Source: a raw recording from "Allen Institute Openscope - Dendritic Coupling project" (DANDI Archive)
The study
Awake, head-fixed mice, free to run on a wheel, watch habituated visual patterns that are violated in later sessions. The project asks whether coupling between apical dendrites and somata depends on how well input matches prediction.

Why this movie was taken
It is one of many sessions, excerpted without selection, so it may be uneventful. Female mouse 647715 (Rbp4-Cre;Camk2a-tTA;Ai93, 159 days), anteromedial visual area. GCaMP6f in layer 5 pyramidal neurons brightens when calcium rises with activity. Two planes were imaged together by two-photon at 9.5 Hz: left, nominal 10 µm, aimed at apical dendrites; right, nominal 342 µm, aimed at cell bodies. Bright cells can ghost at the same spot in the other panel. Clip 0 to 50.12 s, 160 frames, about 0.31 s apart. Movies: 'Touch of Evil' reversed then forward 0.7-9.7 s; 'flower' forward then reversed 10.8-19.8 s; 'Touch of Evil' forward 20.8-29.8 s; 'worms' forward 30.8-39.8 s; 'worms' reversed 40.8-49.8 s; blank screen between. Recorded running was about -1 to 1 cm/s. Motion-corrected and denoised by the authors; 3 raw frames averaged; fixed contrast set per panel, gamma 0.7; scale not recorded; orientation may be rotated or mirrored.

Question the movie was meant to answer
How does activity in each plane vary over time, and does it relate to the other plane, movie direction or running?

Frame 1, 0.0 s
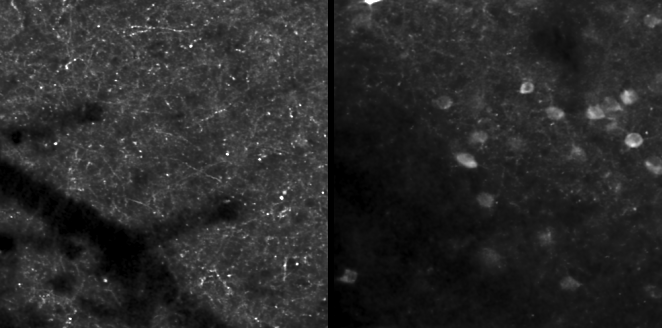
Layer 5 pyramidal neurons, the main output cells of cortex, span both planes. Each soma sends an apical dendrite toward the pia, where it branches into a tuft. In other work, tufts receive much of the feedback from higher areas, while basal and perisomatic dendrites receive more feedforward drive. Back-propagating spikes and dendritic calcium spikes can link the two compartments, and the experiment asks whether that link changes when a familiar movie is violated.

The superficial plane holds a dense mesh of fine GCaMP6f-filled processes, with short in-plane segments and bright puncta that are probably dendrites cut crosswise, spines or some axonal boutons. Blood vessels exclude the indicator and run through it as dark branches. In the deep plane, roughly twenty somata are scattered, several as rings because GCaMP stays largely out of the nucleus. The large surface vessel probably shadows the dim, cell-poor side of this plane, so few visible cells there need not mean few neurons.

The screen is blank and the mouse is essentially still, so this is a pre-stimulus reference. Some somata are much brighter than others, but one frame cannot separate ongoing firing from expression level or focus, and no soma can be traced to its own tuft.

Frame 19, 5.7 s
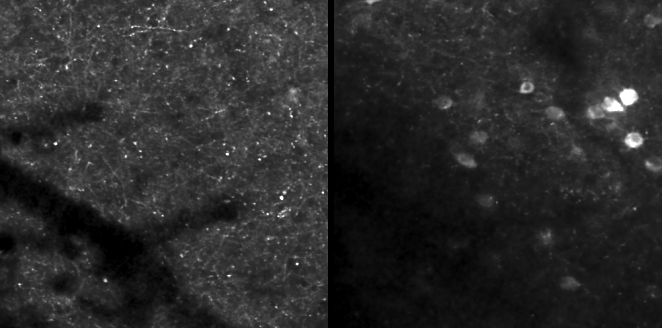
The layer 5 network is firing sparsely, in brief bursts that belong to different cells at different moments. One edge-cluster soma flares at 1.6 s. The elongated soma then flares twice, weakly at 3.2 s and strongly at 4.7 s, and has mostly cleared by 5.7 s. The same few short superficial pieces rise with both of its flares and more strongly with the larger one, so they are a candidate tuft for this cell.

From 3.5 s several separate tuft branches brighten together along their lengths, peak at 3.8 s and fade by 4.4 s. No visible soma rises with them, and the elongated soma is already dimming. Shared timing suggests branches of one neuron, probably lit by a dendritic calcium spike or back-propagating burst, but several neurons could contribute, and the parent soma may lie outside the imaged plane or field.

By 5.7 s two adjacent somata and a nearby ring-shaped one light up together. The diffuse spot now in the superficial plane matches one of these cells' positions, so it is probably a ghost, not tuft activity. These cells may share visual input, perhaps at the switch from reversed to forward if it falls mid-movie, but one coincidence proves nothing. Several somata and tuft segments dimmed just after 0.0 s, so that reference frame probably caught decaying spontaneous transients.

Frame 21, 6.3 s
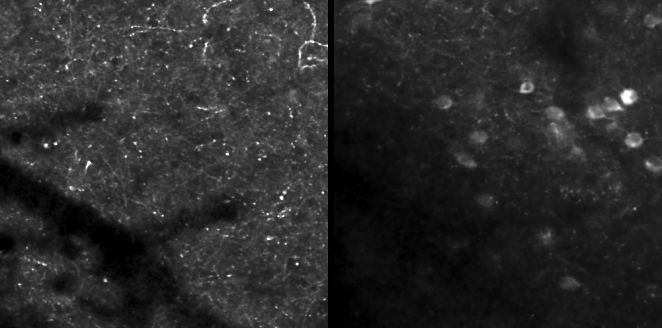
A separate process in the superficial plane is now active while the earlier somatic burst winds down. At 6.0 s a long, winding process lights up along its visible length, together with short pieces nearby, and it stays bright at 6.3 s. Its thin, beaded, sharply looping course could be a spiny tuft dendrite, but a layer 5 axon collateral is also plausible, so this need not be a dendritic event. Calcium rises along it within one frame interval, which suggests a propagating spike or burst rather than isolated synaptic inputs.

A stub and a few puncta close to the large vessel light at the same time. They had already flashed together at 4.4 s, while the winding process was dark, so they probably belong to another neuron.

The three somata active at 5.7 s are probably not the winding process's source. They were already bright before it lit, and a back-propagating spike would arrive within milliseconds. The ring-shaped soma dims first, then one of the pair, while its brighter partner decays last, probably after a longer burst. The superficial spot fades with them, supporting the ghost reading. A blurred patch among the deep somata brightens over the same two frames, probably an out-of-focus cell, so a link to the process remains only possible.

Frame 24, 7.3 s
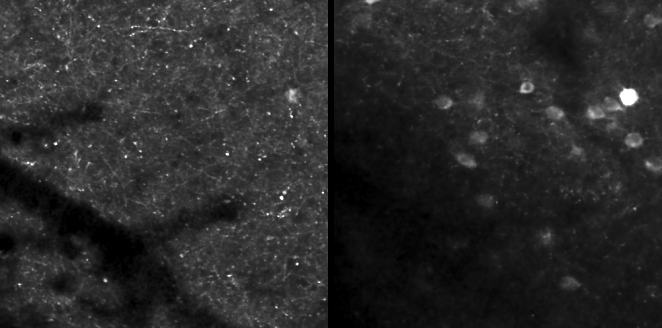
The pyramidal cells keep bursting in turn. The brightest soma, which had been fading since the earlier joint burst, fires again: it is dimmest at 6.6 s, then jumps by 6.9 s and remains at the display limit at 7.3 s, probably because new spikes add calcium before the last load has cleared. Its neighbours do not join, so this is not a repeat of the shared burst. The superficial spot at its position dips and returns with it, strengthening the ghost reading.

A separate ring-shaped soma flares at 6.6 s and is almost back to baseline by 7.3 s, which fits a shorter burst.

The winding process and nearby short pieces collapse together by 6.6 s, as expected if they belong to one neuron and clear calcium quickly through their thin walls. Neither bursting soma explains them, because both rise as the process falls. The blurred deep patch fades alongside it, so a link there remains possible but unproven.

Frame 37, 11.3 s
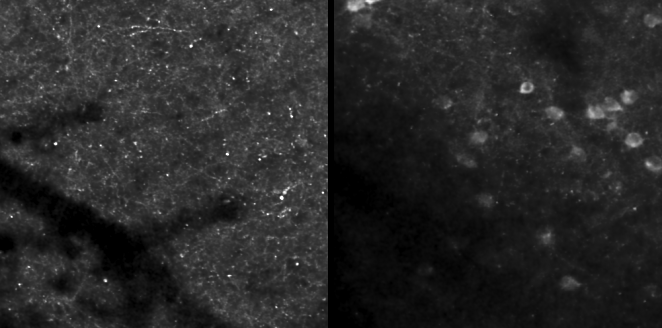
The brightest pyramidal cell keeps firing before it finally clears its calcium. At or near the display limit at 7.3 s, its soma sags to about 7.9 s, rises slightly again by 8.5 s, then falls steadily from 8.8 s and matches its neighbours around 10.1 s. That plateau suggests further spikes before firing stopped, followed by clearance of a large calcium load. The matching superficial spot fades with it, as a ghost would.

Meanwhile, brief events continue in other superficial processes. Scattered segments near the large vessel's lower end and beyond flash at 7.9 s and are gone by 8.5 s; many of them are the segments that were fading in the first frame, so this set has now fired twice. Two blurred deep patches share the 7.9 s timing at different positions, but one of them, the blurred cell beside the dark vessel, was at baseline in the first frame, which weakens that link.

At 8.8 s the stub and puncta close to the large vessel light for the third time, after 4.4 and 6.3 s, again without a soma that follows their rhythm. Another pair of processes lights at 10.7 s and vanishes by 11.3 s, too close to the flower movie's 10.8 s onset to call evoked.

By 11.3 s, about half a second into that movie, a soma at the deep plane's edge has brightened after a slow start around 10.7 s. This could be a visual response, but one trial cannot separate it from spontaneous firing.

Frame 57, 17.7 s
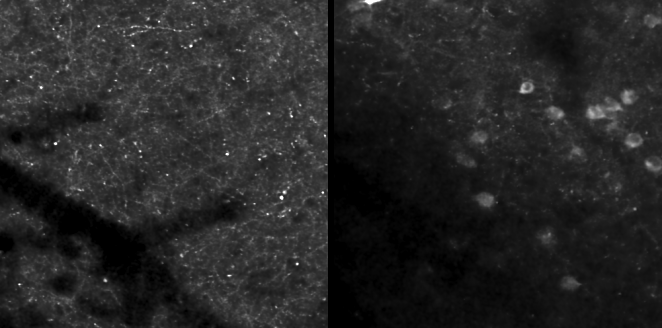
During the flower movie, separate layer 5 ensembles take turns firing. Different superficial branches light up near the large vessel at 13.6 s, across the central field at 15.4 s, and as widely spread curved and hooked pieces at 16.7 to 17.0 s. Each set has faded within about a second. Simultaneous lighting along whole segments suggests spikes spreading through tufts, though some pieces may be axonal.

One soma, low in the centre of the cell group, fires two bursts. It jumps between 14.5 and 14.8 s, falls to about a third of that rise by 16.1 s, jumps again by 16.4 s and is still clearing at 17.7 s. At 14.8 s a scatter of short superficial pieces, spread over much of the field, lights with its first burst and fades faster than the soma. They barely respond to the smaller second burst, as expected if weaker spiking attenuates on the way to the tuft, so they are a candidate soma-tuft pair.

The pointed soma and a blurred cell beside the dark vessel flash near 15.4 s with the central branches, which makes them candidate partners, but shared timing cannot prove continuity. A mid-movie switch to reversed would fall near 15.3 s, just before those flashes and between the other soma's bursts, so a response there cannot be excluded.

The edge soma that brightened near movie onset is almost at baseline by 13.2 s and stays low at 16.7 s, so its response was not sustained. A different cell, cut by the border, brightens from 16.4 s.

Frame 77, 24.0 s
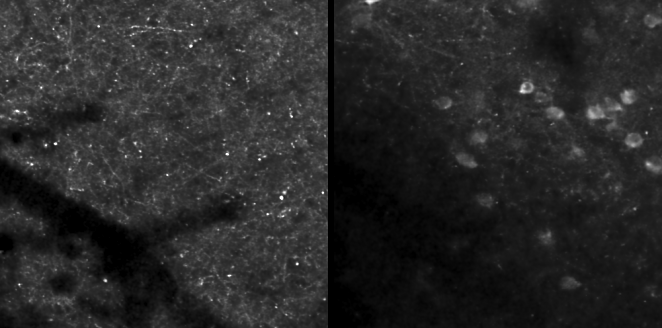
Tuft-layer and somatic activity again separate in time. At 18.6 s, late in the flower movie, several superficial processes light together: pieces near the small side vessel, a beaded stretch and a long process beside the large vessel, and a short segment beyond it. All have faded by about 19.2 s, with no matching flare among the well-focused somata. The pieces near the small vessel and the beaded stretch had also lit together at 13.6 s, so that subset probably belongs to one neuron, while the others joined only now. An unseen parent soma could have fired each time, so this does not show dendrite-only activity.

The lower central soma has cleared most of its calcium by 18.6 s, about two seconds after its second burst, and drifts down slowly after that. Both planes are quiet as the blank begins and ends.

Somewhat over half a second into forward 'Touch of Evil', at 21.4 s, a corner cell, its neighbour at the border and a soma near the opposite corner flare weakly together, and an isolated ring-shaped soma peaks at 22.1 s. The blurred cell beside the dark vessel follows at 22.4 s. The superficial plane stays almost dark, so this cluster has little tuft counterpart, and a single onset cannot show that it was evoked.

At 23.3 s a few central superficial pieces brighten with a blurred deep patch above the central soma. The elongated soma then peaks at 23.6 s, and by 24.0 s a faint cell beside the bright ring-shaped one is rising. New short processes near the small vessel light over the same half second, a weak candidate pairing across planes.

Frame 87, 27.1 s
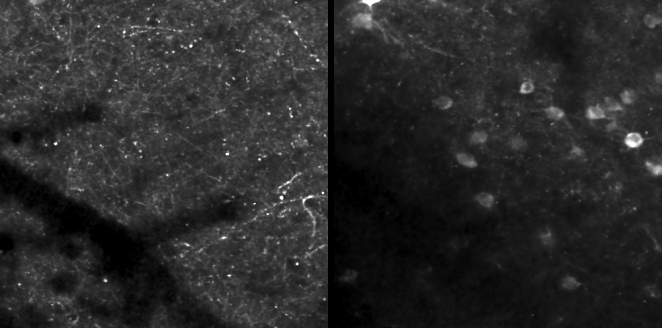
A quiet spell gives way to a run of bursts about 5 s into forward 'Touch of Evil', with signals in the two planes now partly overlapping in time. The ring-shaped soma near the edge, the isolated soma and a corner cell flare at 25.8 s. The elongated soma follows strongly at 26.2 s, together with a bright superficial process above the small side vessel. That process stayed dark during this soma's burst at 4.7 s, so it is a doubtful partner. A small, separate superficial piece is more consistent, because it lit with the elongated soma's flares at 3.2 and 4.7 s and does so again now.

An edge soma fires by 26.5 s. The ring-shaped soma, which had been dimming since 25.8 s, fires again by 27.1 s, as widely spaced processes including a hooked one light together, probably through propagating spikes. A corner cell and its neurites brighten too.

This hooked set has fired before: the same processes lit at 16.7 to 17.0 s. The ring-shaped soma and the corner cell were both at baseline then, so neither is a consistent source. A cell cut by the border brightened near both events but also at other times. The parent therefore probably lies out of view. The faint trace among the deep cells matching the hook is probably a ghost.

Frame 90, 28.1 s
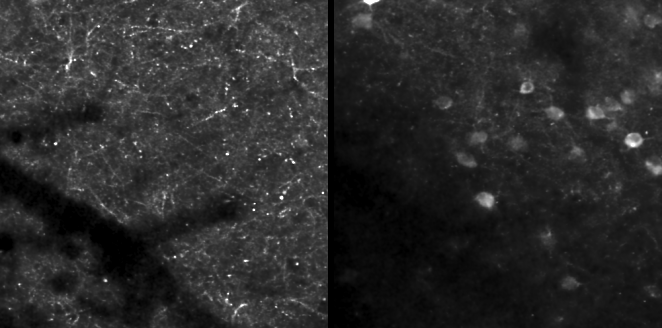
The tuft layer has just gone through its most widespread activation so far, 7.3 s into forward 'Touch of Evil'. By 28.1 s, branched processes light in one frame interval across the far side of the field and near its opposite edge. Several are forked and thickened at branch points, which favours tuft dendrites over axons, and their spread suggests spikes invading tufts of several neurons. Neighbouring puncta and vessels stay sharp, so a focus shift is unlikely.

No well-focused soma rises with them. Blurred deep patches near the edge do rise at 28.1 s, making out-of-focus parents plausible. The lower central soma flares at 27.7 s, one interval earlier, and is already dimming, so that burst is unlikely to have driven the forked tufts. Instead, the scattered short pieces that lit with its 14.8 s burst respond again, weakly, at 27.7 to 28.1 s, which supports them as its tuft.

A short oblique process brightens gradually from 27.1 to 28.1 s. It starts before the lower central soma and climbs over several frames, so it probably belongs to a different neuron.

The hooked process fades by 27.7 s, while the ring-shaped soma and the corner cell both peak at 27.4 s. Shared timing here cannot outweigh the silence of both cells when the same hook lit about ten seconds before.

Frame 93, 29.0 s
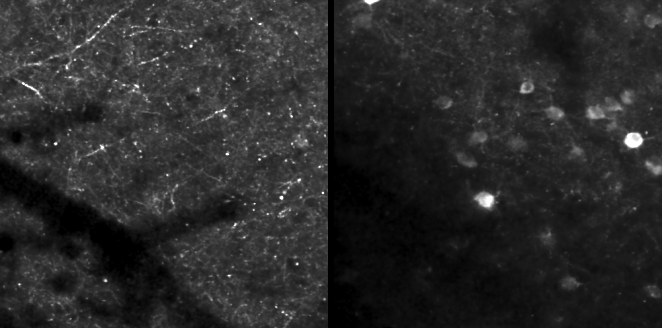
Two layer 5 neurons fire fresh bursts about 8 s into forward 'Touch of Evil', and one of them now has the best evidence for a linked tuft. The lower central soma dims through 28.7 s, then flares at 29.0 s, more strongly than before. In the same frame the scattered short pieces that lit with its bursts at 14.8 and 27.7 s light again, at their brightest. The same separated segments have therefore risen with three bursts of one soma and stayed dark between them, apart from a faint response to its small 16.4 s burst. That argues for branches of one neuron driven by propagating spikes, although a synchronous neighbour or axonal pieces cannot be excluded.

The bright ring-shaped soma near the edge, still loaded with calcium, reaches the display limit at 28.7 s. A long process and a separate short segment light with it and strengthen at 29.0 s. This is only a candidate pair, because that soma also fired at 25.8 and 27.4 s without them.

The forked tufts fade over 28.4 to 28.7 s, as do the blurred deep patches near the edge, which keeps out-of-focus parents plausible. The short oblique process holds a nearly constant signal throughout, so it follows neither soma; a small piece crossing beside it belongs to the set that lights with the lower central soma.

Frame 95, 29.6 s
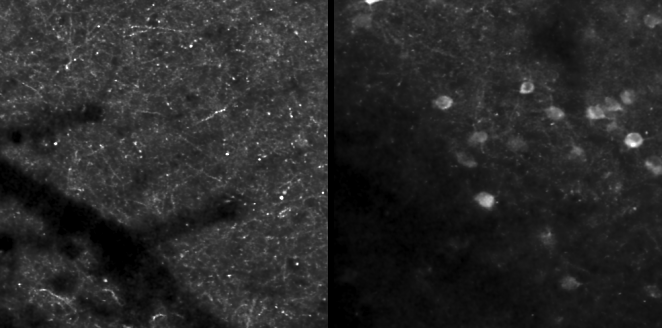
The two bursting somata are now clearing calcium as another neuron and a new set of superficial processes become active, just before the movie ends. The bright ring-shaped soma and the lower central soma dim by 29.6 s but stay well above their neighbours. The scattered pieces that rose with the lower central soma have nearly vanished by 29.6 s while the soma still holds about half its rise, as expected if thin branches with a high surface-to-volume ratio clear calcium faster. The long superficial process and the short segment beside it have faded over the same interval.

The short oblique process is still bright at 29.6 s, so its slow signal remains separate from that soma.

At 29.6 s an isolated ring-shaped soma farther from the edge brightens, in the same frame as several curved processes beyond the large vessel. Their joint onset is tempting evidence of a pair, but the same curved processes lit at 16.7 s while this soma stayed at baseline, and this soma has flared at 22.1 and 25.8 s without them. The coincidence is therefore probably chance, and an unseen parent or axonal activity is more likely.

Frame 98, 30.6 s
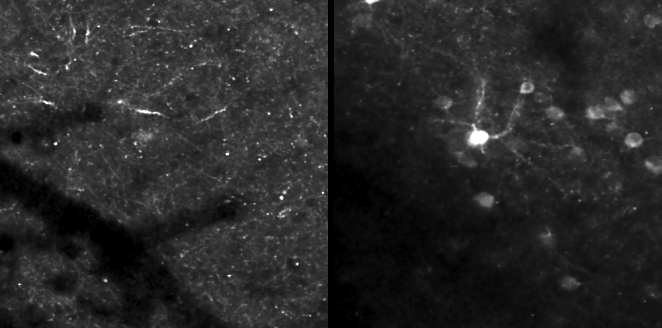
A central layer 5 neuron fires a strong burst during the blank screen, and calcium rises throughout its visible arbor. Its soma and nearby dendrites brighten slightly at 30.3 s; by 30.6 s the soma reaches the display limit and several dendrites light out from it, probably through back-propagating spikes. These may be basal or oblique dendrites, or a tilted apical branch.

Superficial processes follow the same two steps: a segment near the small side vessel rises at 30.3 s, then strengthens at 30.6 s with scattered short pieces. The pieces had been dark while this soma was silent, and their positions and angles differ from the deep dendrites, so they are not simple ghosts; the diffuse patch matching the soma probably is. This is a good candidate soma-tuft pair, though it rests on one event, whereas the lower central soma's set has recurred with several bursts. The central burst begins before 'worms', so that movie did not evoke it; an offset response or spontaneous firing remains possible.

The isolated ring-shaped soma and the curved processes beyond the large vessel both fade by 30.3 s, but those processes also fired at 16.7 s without this soma, so their pairing stays weak.

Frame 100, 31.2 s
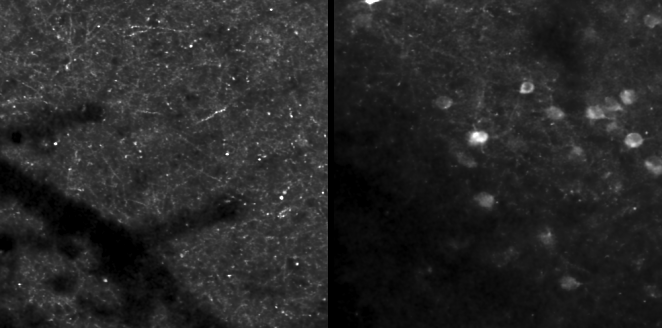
The central neuron has stopped bursting or slowed sharply, and its compartments clear calcium at different rates. Its deep dendrites have already dimmed by 30.9 s and are only faint traces by 31.2 s. Its soma, still at the display limit at 30.9 s, has just dropped below it, so its true peak is hidden. Thin dendrites have more membrane per volume for pumps to extrude calcium, which probably explains much of this difference.

The superficial segment near the small side vessel and the short pieces beyond that vessel dim on the dendrites' schedule and have largely faded by 31.2 s. Having shared a two-step rise and now a decay, they remain the best candidate tuft for this cell, though another neuron firing in synchrony could look the same. The separate oblique process stays bright, so it probably belongs to a different neuron.

'Worms' began at 30.8 s, yet no new widespread response appears in either plane within the first 0.4 s.

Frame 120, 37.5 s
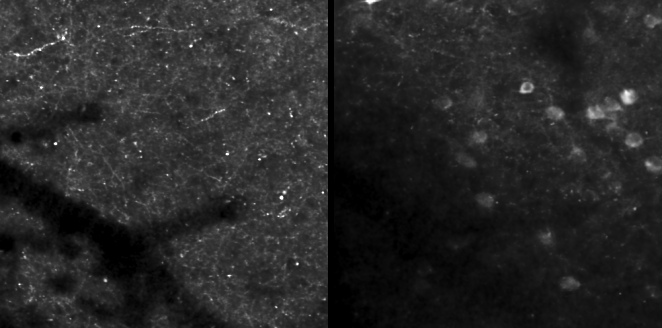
The tuft layer stays almost silent for the first six seconds of forward 'worms', while a few somata fire one at a time. The central soma, below the display limit at 31.2 s, loses most of its remaining signal by 32.2 s and is near its neighbours by 33.4 s, consistent with its burst having ended. A soma at the border brightens from 31.5 s and holds a low plateau until about 33 s, probably through repeated modest firing, and a soma in the edge cluster fires briefly at 34.7 to 35.0 s. No strong superficial event accompanies either.

By 36.6 s a different soma in the edge cluster reaches the display limit, while adjacent cells barely change. It is still clearing at 37.5 s, when a beaded superficial process in a far corner lights along its length, alongside fainter pieces near the opposite edge. Parts of this process also lit at 15.4 to 15.8 s, when the cluster soma was not bursting. No well-focused soma rises with it now, so an unseen parent is plausible.

The oblique process has stayed bright for about ten seconds, too long for one GCaMP6f transient, and it was also bright in the first seconds of the recording before fading. Repeated activity probably sustains it.

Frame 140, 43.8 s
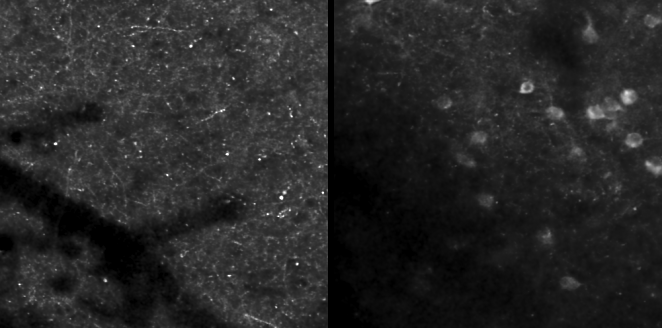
Layer 5 activity again alternates between compartments, with no widespread shared response to the start of reversed 'worms'. The corner process fades by 38.1 s as a different set of superficial branches lights around the small side vessel, across the central field and beyond the large vessel. No well-focused soma flares then, but a blurred deep patch just above the central soma rises with the central branches and peaks with them at 38.8 s. The same patch and some of the same pieces rose together, weakly, at 23.3 s, so an out-of-focus cell or apical trunk there is a good candidate parent for that part. All have faded by 39.7 s.

Both planes are quiet at 40.7 s. An isolated soma flares at 41.6 s, within a second of the 40.8 s movie onset, and is largely cleared by 42.6 s. At 41.9 to 42.2 s a long process in the central field lights. It had lit at 15.4 s with the pointed soma and the cell beside the dark vessel, but both are at baseline now, so neither is its regular partner.

By 43.8 s, the pear-shaped neuron beside the dark vessel fills with calcium through its soma and attached dendrite, as a short process lights at the opposite edge of the superficial plane. That process also lit at 3.5 and 13.6 s without this neuron, so the pairing is weak. The persistent oblique process sinks to a minimum near 41.6 s and recovers by 44.1 s, favouring repeated activity over a fixed high resting signal.

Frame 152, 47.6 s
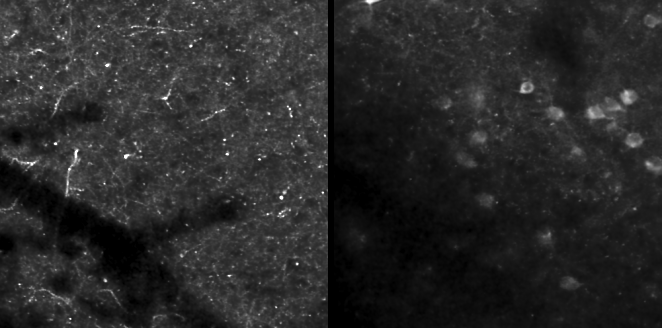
The most informative event is a repeat: the same superficial segments fire together twice, about 1.3 s apart, during reversed 'worms'. At 46.3 s a thick, straight segment beside the large vessel, a branched piece along that vessel and a short bright stub light together. They dim by 47.0 s and return at 47.6 s, so they probably belong to one tuft invaded by two separate spikes or bursts. No well-focused soma follows this rhythm, but a blurred patch in the shadowed deep region rises both times, a good candidate for a hidden parent.

Other processes join only the second time, and their history marks them as other neurons. The curved ones beyond the large vessel lit on their own at 16.7 and 29.6 s. The central pieces last lit at 38.5 s with the blurred patch above the central soma, and that patch rises with them again now, its third joint event. Several neurons are thus active almost together.

Earlier, a clustered soma climbs from 44.1 s and peaks at 44.8 s. At 45.1 s a long, beaded process and a short segment light and vanish by 45.7 s, as a cell at the corner border brightens and stays bright. The same two processes lit at 28.7 to 29.0 s without a fresh rise in that cell or the clustered one, while the ring-shaped soma that fired then is silent now. None of these somata is a consistent source.

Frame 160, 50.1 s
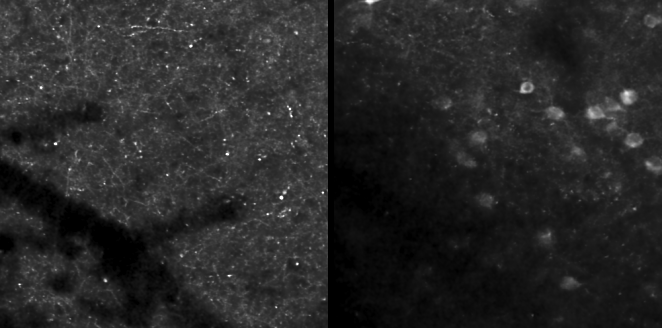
One layer 5 soma in the edge cluster fires a strong burst just as the repeated tuft event dies away. It is unremarkable at 47.6 s, reaches the display limit by 47.9 s, then clears most of its calcium by 50.1 s while adjacent cells barely change. The superficial segments were already bright before it rose, so this burst is unlikely to have driven them.

The curved and forked pieces have mostly faded by 47.9 s, while the thick straight segment stays bright and dims by 48.5 s. Because those pieces have fired at other times without the thick segment, separate neurons explain the difference best, though a larger calcium load or slower clearance in the thicker branch could add to it. The blurred deep patch above the central soma lags its superficial pieces slightly and fades by 48.5 s, as a deeper, thicker compartment of the same cell might.

The oblique process weakens gradually, further evidence against a fixed resting signal. No widespread response follows the return to blank at 49.8 s, though only about 0.3 s is seen. With so few trials per condition and almost no running, this excerpt cannot establish an effect of either movie direction or locomotion.

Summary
Layer 5 pyramidal neurons fire sparse bursts, and GCaMP6f reports the calcium that follows in their somata and tufts. Activity passed among small, changing groups of cells. Three neighbouring somata rose together at 5.7 s; superficial branches lit in successive sets at 13.6, 15.4, 16.7 and 18.6 s; and forked tufts gave the broadest activation at 28.1 s, without a matching well-focused soma. Many sets returned: a hooked set at 17.0 and 27.1 s, curved processes at 16.7, 29.6 and 47.3 s, a long process at 29.0 and 45.1 s. The lower central soma burst at 14.8, 27.7 and 29.0 s, and the same scattered superficial pieces rose each time. At 30.6 s, during a blank screen, a central neuron filled its soma and nearby dendrites while superficial segments rose in the same two steps; thin processes cleared first, probably because pumps empty them faster. Tufts were quiet early in forward "worms". One set fired twice, at 46.3 and 47.6 s, and an edge-cluster soma burst at 47.9 s. Back-propagating or dendritic calcium spikes probably drove many branch-wide events, but some processes may be axons.

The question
Partly. The movie clearly shows how activity varies: superficial events usually faded within about a second, while somatic signals often lasted longer. The planes are linked for some cells. The lower central soma and its scattered pieces are the best pair, because they rose together in three strong bursts and the pieces barely followed a weaker one at 16.4 s. The central neuron at 30.3 to 31.2 s is a good single-event pair. Two blurred deep patches also tracked superficial sets, one at 23.3, 38.8 and 47.6 s, the other at 46.3 and 47.6 s. Recurrence argues against other coincidences: the hooked, curved and long processes each fired again while a soma that once lit with them was silent. In primary visual cortex, almost all tuft events were also seen in the soma, while about 40% of somatic events faded before the tuft (PMC6974354), so unmatched superficial events here more likely reflect hidden parents than uncoupling. Ghosts also mimic coupling at somatic positions. Movie direction is not answered: there was no consistent onset or reversal response, and each condition has few or single trials. Running is not testable because the mouse barely moved.

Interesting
First, the lower central soma's superficial pieces scaled with its bursts: strong at 14.8 and 29.0 s, weaker at 27.7 s, nearly absent at 16.4 s. This may be attenuation of weak spiking on the way to the tuft. I am confident of the shared timing, less so of shared ownership, which tracing from a sparse label would test.

Second, the oblique superficial process changed over many seconds: bright at the start, dim near 20 s, bright from 28 s, dim near 41.6 s, then recovered and weakened again. It could be a repeatedly active dendrite or axon. I am sure that its signal changed, but not of its identity. Faster imaging and tracing would help.

Third, the 28.1 s event spanned distant tufts within one frame interval, suggesting shared input, perhaps feedback or neuromodulation. The event is clear, but its cause is a guess. Many movie repeats would test whether it is stimulus-locked; pupil recording and silencing feedback axons would test arousal and top-down input.

